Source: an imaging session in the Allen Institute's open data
# Cells that wake when the mouse rests: the floor of layer 4 in visual cortex

When this mouse stopped running, most of the responsive neurons in the middle of its visual cortex lost much of their grip on the screen within seconds. Just beneath them, a few large neurons waited. For ten seconds they did nothing new. Then, over the next minute, they became several times as active as they had been at the end of the run, even when the screen was blank. The two groups lay only tens of micrometres apart, and they followed the animal's state in opposite directions and at different speeds.

The contrast is visible because the imaged volume seems to cut the border between two layers, and because the mouse divided its hour into long runs and long rests. All measurements below come from this one session in one animal. Published work and guesses are marked as such.

## The tissue and the hour

In the standard account of primary visual cortex, layer 4 is a dense sheet of small excitatory cells that receives the main input from the eye by way of the thalamus. Below it, layer 5 holds larger pyramidal cells, which gather signals from the layers above and send output to other cortical areas and to the rest of the brain.

Excitatory neurons of a five-month-old male mouse carried the calcium indicator GCaMP6s, which brightens when a cell fires. As part of the Allen Institute's V1 Deep Dive, six planes from 338 to 418 µm deep were imaged six times a second, over a field taken to be 400 µm wide. The head-fixed mouse had no task. It saw drifting gratings, either full screen or in a patch, along with flashing spots, photographs, a repeated film and a grey screen. It ran for 56% of the time, typically at 38 cm/s. It spent 34% at rest, meaning still and more than 20 seconds past its last run.

Many neurons showed up in several planes, so 2,352 outlines reduce to about 1,300 distinct cells. Of these, 1,246 form a carpet of mostly small cell bodies, typically 11.5 µm across, which I take to be layer 4. The other 52 are at least 13 µm across, typically 14.6 µm, and lie in the two deepest planes, nearly all along one side. They are probably the top of layer 5, entering the volume at a slant. Size and position are the only evidence for these identities, and I drew the dividing line after seeing the cells, so I simply call them small and large.

A cell's "signal" is its fluorescence above baseline, in percent, after removing the glow of the surrounding mesh of axons and dendrites, the neuropil. Noise alone gives an average signal of a few percent.

## A third of the large cells prefer rest

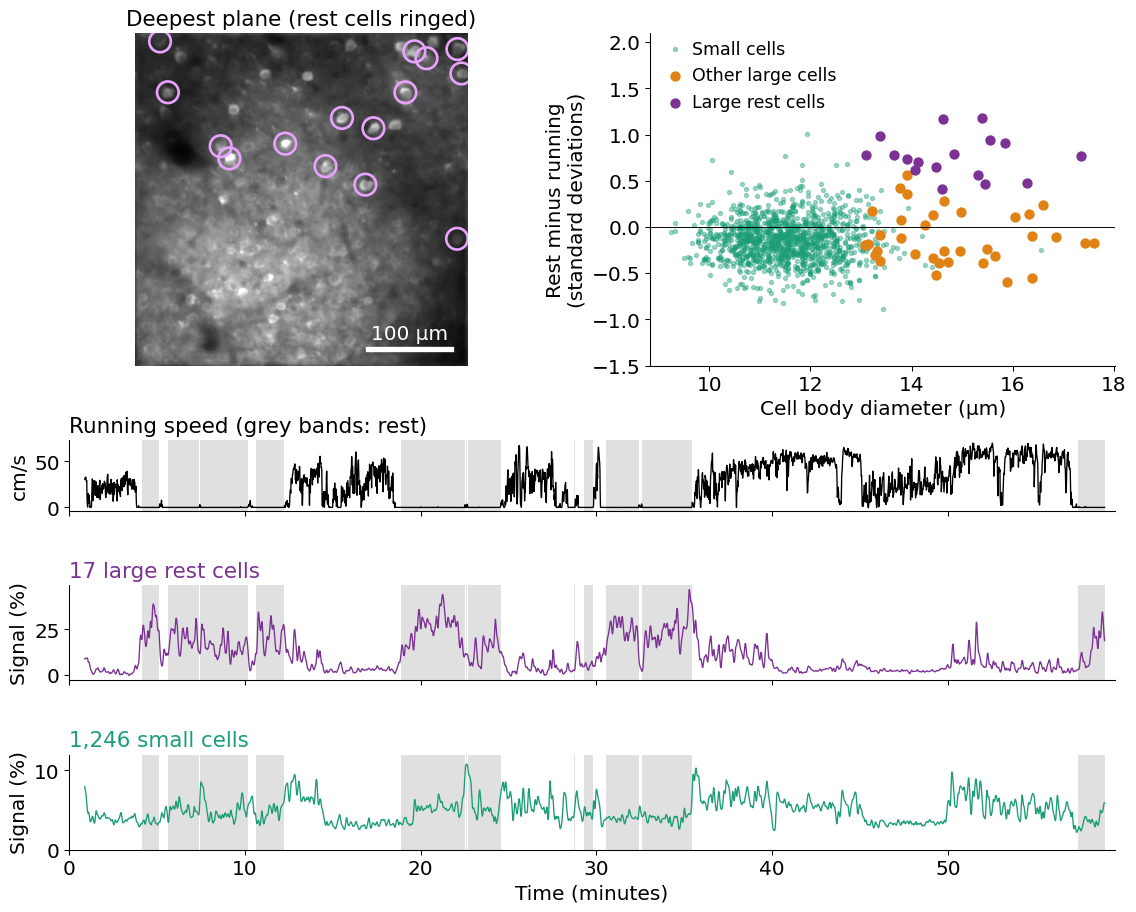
With the type of stimulus taken into account, 30% of small cells were reliably more active during running and 5% during rest; chance would give 2.5% each way. The large cells were split. About a quarter preferred running, but 17 of the 52, a third, preferred rest. I call these 17 the rest cells.

The preference lasted. Large cells picked out for it in the first 22 minutes went on, in the remainder of the session, to produce 4.1 calcium transients a minute at rest and 1.4 during running. Part of that gap came from what was on the screen: for the same kind of stimulus, rest raised their rate about 1.7-fold. Even the average signal of all 52, chosen by anatomy alone, rose from 5.5% to 10.5%. Rest cells needed no picture. In the 42 seconds of rest on the grey screen their signal was 16%, against 3% during running. Running did not shut them off entirely, however. Photographs still drove them to 13% in the running mouse, against 30% at rest.

Neither depth nor size alone explains the preference. Only 10 of the 147 small cells in the same two planes shared it, as did only 3 of 50 cells in the upper planes that were big enough to count as large. A shift of focus is an unlikely cause, because the extra activity came as distinct transients and spared most immediate neighbours. Nor was it borrowed from the neuropil, which on average brightened with running. With no neuropil correction at all, at least 10 large cells still preferred rest, against fewer than 1% of small cells.

There is a precedent in motor cortex. Schiemann and colleagues (2015) found that movement quiets some layer 5 output cells by smoothing away the voltage swings that carry them to threshold, while noradrenaline excites others. The same could happen here. It is not a general rule for layer 5: Yogesh and Keller (2024) found that running and acetylcholine both strengthen layer 5 responses in visual cortex. Rest cells look like a subset with a rule of their own.

## Rest takes a minute to arrive

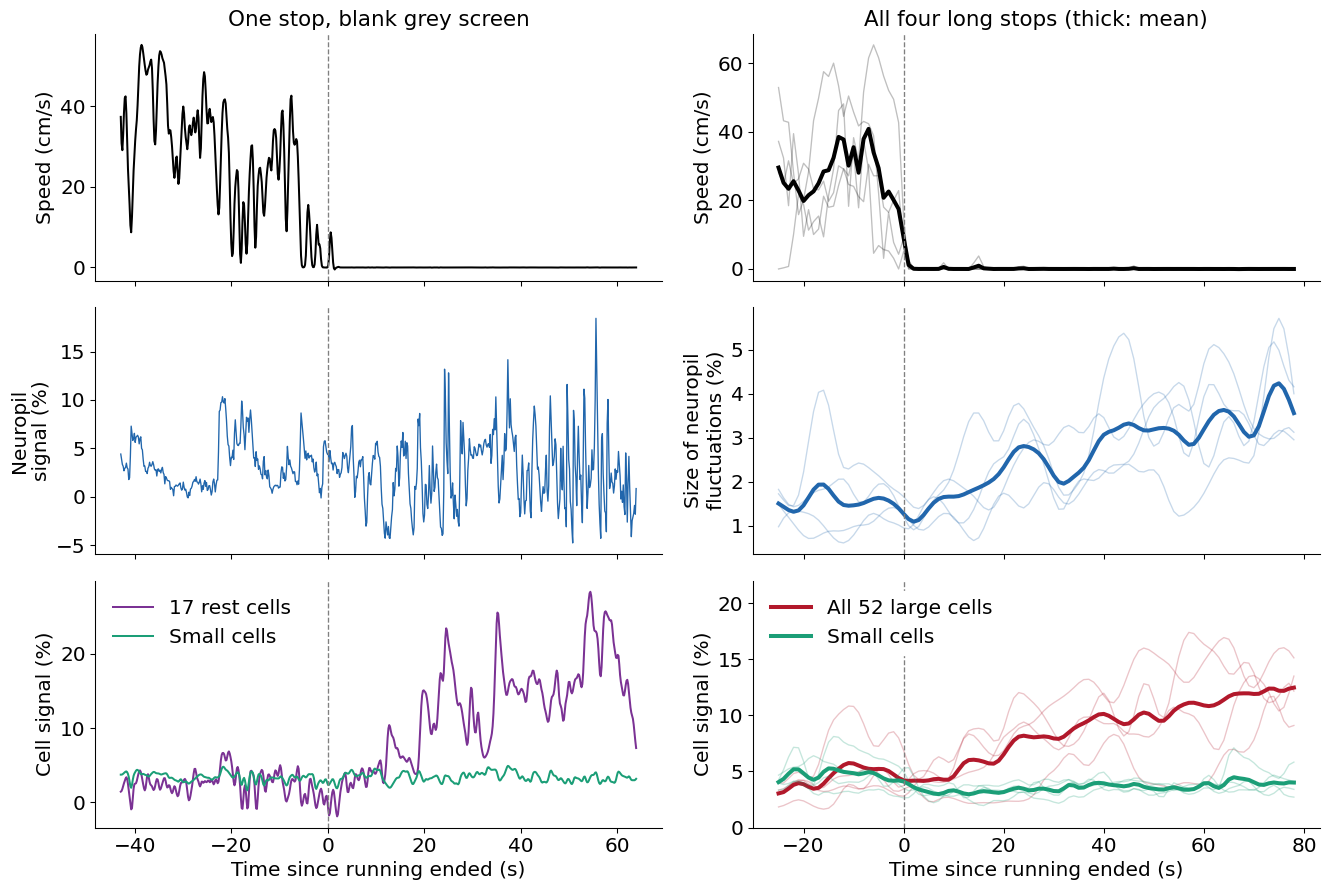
Four times, a sustained run gave way to more than a minute of stillness. The small cells' mean signal fell from 4.7% to 3.3% within the first ten seconds, although the one stop on a grey screen brought no fall. The large cells did not rise in that time: their signal was 4.8% before the stop and 4.2% just after. It then climbed to 8.6% at 20–40 seconds and 11.9% at 60–80 seconds. Rest cells reached half their eventual rise after 13, 24, 30 and 35 seconds on the four occasions. Their climb reflects more frequent events, from about one a minute to nearly five, so it is not just a lingering indicator.

The neuropil changed at a similar pace. During running on the grey screen it was smooth. As rest deepened it broke into sharp surges, and its fluctuations between 0.3 and 2 cycles per second grew from 0.8% to 2.9%. They were larger at rest under every kind of stimulus. Such surges are the expected mark of a synchronised cortex, in which many inputs rise and fall together.

The small cells' visual performance did not wait for this change. Their pattern of activity during the film matched the pattern from other, fast-running viewings with a correlation of 0.33 in fast running and 0.21 in slow running. In the first ten seconds of stillness the match was already down to 0.13, about where it stayed in long rest.

Leaving rest was quick, and took very little movement. At all nine stirrings after half a minute or more of stillness, the share of active small cells rose, on average from 3.6% to 9.6% within ten seconds. Five of the nine were mere shuffles that never exceeded about 8 cm/s. Rest cells dropped at seven of the nine.

The circuit therefore seems to keep two clocks, a fast one tied to movement and a slow one tied to settling down. Reimer and colleagues (2016) showed that after a run the activity of noradrenaline axons in cortex fades quickly, while that of acetylcholine axons fades slowly along with the pupil. My guess is that a slowly fading arousal signal of this kind holds back both the surges and the rest cells.

The surges may in turn help to fire the rest cells. About 70% of their transients at rest began while the neuropil was on an upswing, where chance gives half. Over longer stretches of rest, however, their activity tracked the size of the surges only weakly, with a correlation of 0.17. The surges thus predict when a rest cell fires better than how much.

## Running amplifies layer 4's picture

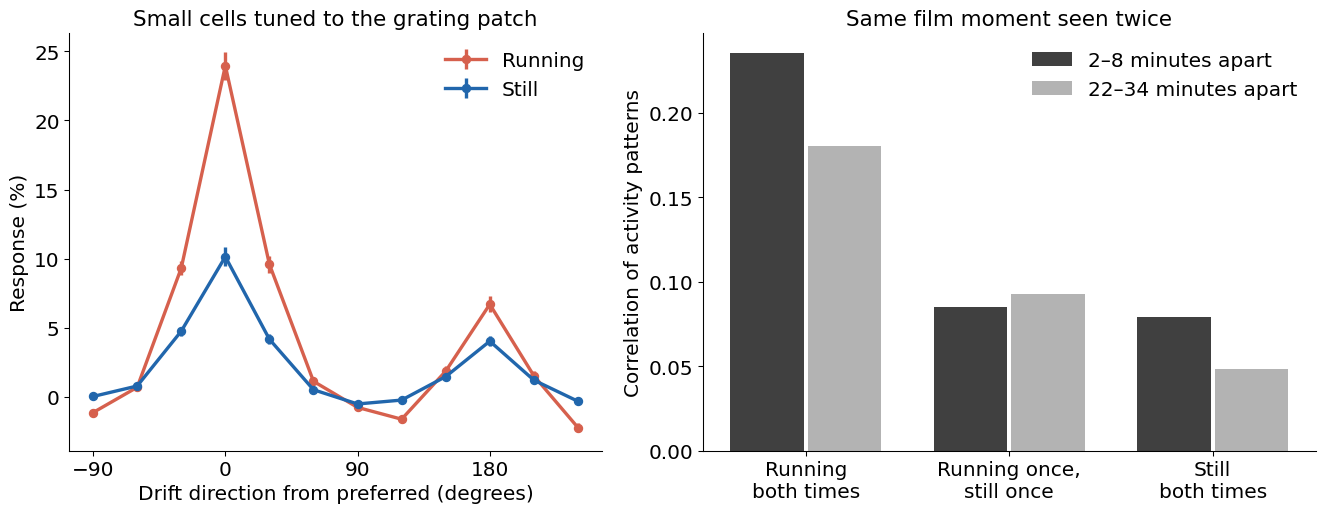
The grating patch happened to be shown once while the mouse sat almost entirely still and once while it ran almost without pause. In the still block, 7% of small cells distinguished reliably among the gratings. In the running block, 36% did. The response of tuned cells to their preferred grating rose from 10% to 24%, while the tuning curve kept nearly the same shape. From the whole population, the direction of drift could be identified on 49% of single trials in the still mouse and 80% in the running mouse, where guessing gives 8%.

The running block came later, but elapsed time is a poor explanation. In the opening block of full-screen gratings the mouse ran first and sat afterwards, and accuracy fell from 77% to 52%. The film gave the same answer. Two viewings of the same moment evoked patterns that correlated at 0.21 if the mouse ran both times and 0.06 if it was still both times.

Running did not simply add activity. On the grey screen, 2.2% of small cells were active at a given moment during running and 2.6% at rest. With flashing spots the figures were 8.8% and 2.8%. Running multiplied what the screen supplied. This agrees with the well-known gain increase described by Niell and Stryker (2010). Disinhibition within cortex, stronger thalamic input and a more widely opened eye are all plausible sources, and this recording cannot separate them.

## The resting cortex answers the flash more and its position less

A dull explanation would be that the resting mouse shut its eye or looked away. This deserves weight, because pupil size was not available and the eye camera lost the reflection from the cornea for 98% of rest, against 28% of running. The reflection also kept to the fast clock: it was missing for 70% of the first ten seconds of stillness, and reappeared at every stirring. The lids may well have drooped.

Yet the eye was still delivering an image. Receptive fields, the small regions of the screen to which cells respond, peaked on average at the same spot position at rest as during running, displaced by only a fraction of a spot's width.

One visual response actually grew. The spot pattern changed about three times a second, and the neuropil pulsed in time with every change. That pulse was 1.7% at rest and 0.7% during running, and it was larger in both separate periods of rest with this stimulus. Meanwhile the extra neuropil response to a spot falling inside the local receptive field halved, from 0.9% during running to about 0.45% in the still mouse.

So the resting tissue responded more to the fact that something had changed, and less to where. Dimming by an eyelid would not easily produce both effects, although it may contribute to the second, and to the weaker responses to gratings and film. A plausible mechanism is that the resting thalamus and cortex tend to fire in shared bursts, which any abrupt change can trigger.

## Small cells favour a patch, large cells the whole screen

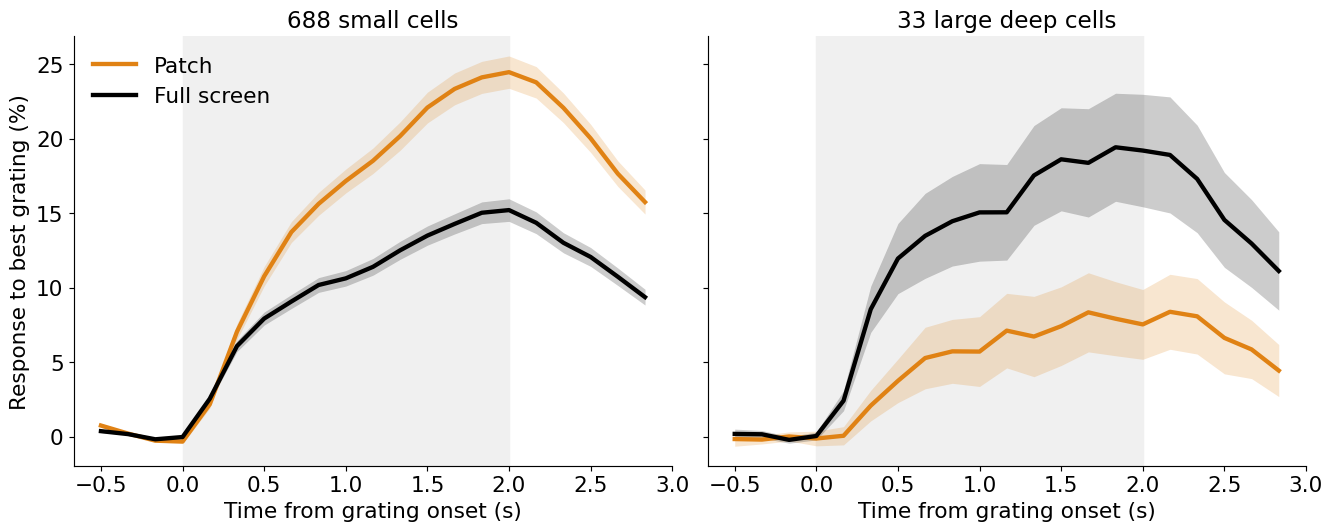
The two populations also disagreed about how much of the screen a grating should fill. In the running mouse, the 688 small cells with grating tuning answered their best patch with a signal of 18% and their best full-screen grating with 12%. In all, 62% favoured the patch. The 33 tuned large cells did the reverse, giving 6% to the patch and about 15% to the full screen, and 24 of them favoured the full screen.

Large cells lay to one side of the field, so the patch might have been off centre for them. Small cells in the same strip of cortex still favoured the patch in 62% of cases. But those in the strip's two deepest planes split evenly, 13 of 27, so the change may follow depth as well as cell size.

The mouse also ran faster during patches, at 52 against 21 cm/s, which could flatter the patch response. However, full-screen responses did not grow with running speed, and in still trials small cells again gave more to the patch, 7.6% against 4.7%. Large cells leaned the other way, 3.4% against 5.4%, though on too few trials to be sure.

A weaker response to a larger stimulus is called surround suppression. In the upper layers it is known to depend partly on somatostatin interneurons that pool activity across a wide area (Adesnik and colleagues, 2012). The small cells may receive similar inhibition or inherit suppression from the thalamus. The large cells may sum input over a wider territory, so that the surround adds more than it takes away.

## The large cells divide the work

The large cells that liked gratings were mostly not the ones that liked rest. Only 5 of the 17 rest cells were tuned to gratings, compared with 28 of the other 35 large cells, a split that chance would give less than once in a thousand. Tuning was judged during running, when rest cells are quiet, but including the still trials barely changed the split. About four in ten of those 35 preferred running, much as small cells did. Rest cells were not blind, since 15 of the 17 followed the film, if less faithfully than the other large cells.

Layer 5 is known to contain intermingled classes, some projecting within the forebrain and others to the midbrain and brainstem. It is tempting to map the two kinds of large cell onto them, but that is a guess, and the cells may lie on a continuum. Rest cells also tended to be the brightest large cells. This could reflect steady firing, or a heavier load of indicator that alters their behaviour.

## Activity is sparse, but nearly every detected cell takes part

A typical small cell produced 0.9 clear transients a minute, with most cells between 0.5 and 1.7. A typical transient rose 34% above baseline and lasted a little over two seconds at half height. Large cells produced about half as many again, of similar size and length. These events probably mark bursts of spikes, and single spikes would mostly be missed.

About 5% of small cells were active at any moment, and never more than a fifth. The work was widely shared: the busiest tenth produced only 21% of the transients. Although just 55% of small cells were tuned to some grating, 92% responded repeatably to the film. Cells that never fired would have gone undetected, so these shares describe the active population.

Among these cells, sparseness thus comes from taking turns. The likely reason is that each needs a particular combination of features to overcome inhibition, and a varied film eventually supplies that combination for almost all of them.

## Preferences hold steady and owe little to neighbours

State changed the strength of responses far more than their content. The 178 cells tuned to full-screen gratings at the start shifted their preferred orientation by a median of only 5–8° when tested 44 minutes later. Of these, 87% stayed within 30°, where chance gives a third. Between the still and running patch blocks the median shift was about 10°. Film patterns during running were somewhat less alike half an hour apart than minutes apart, 0.18 against 0.24. But close pairs from the slower early runs reached only 0.16, so speed may account for this apparent drift.

Position in the tissue predicted where a cell looked, and little else. Receptive fields moved in an orderly way across the field. Yet cells 15–40 µm apart differed in preferred orientation by 46°, and cells more than 200 µm apart by 44°, with 45° expected at random. The film responses of close neighbours correlated at only 0.025, falling to 0.016 beyond 300 µm, whereas a cell matched its own responses on other viewings at 0.37. Removing less of the neuropil lifts near and distant pairs alike, but only to about 0.1. A vertical separation of about 50 µm or more lowered the neighbours' figure only from 0.027 to 0.021.

Among 218 cells with clear receptive fields, 55% preferred bright spots and 45% dark ones, and neighbours agreed only half the time. Tring, Duan and Ringach (2022) did find bright-preferring and dark-preferring domains in mouse visual cortex, using a larger field that was mostly in the upper layers. This smaller sample shows none, though it could miss weak ones.

The probable basis for such stable, private preferences is that each cell draws on its own fixed set of inputs, while arousal acts on the whole sheet. In this mouse that shared influence pushed nearby cells in opposite directions. A run strengthened layer 4's report of the screen, and a minute of stillness brought out a small group of cells just beneath it.

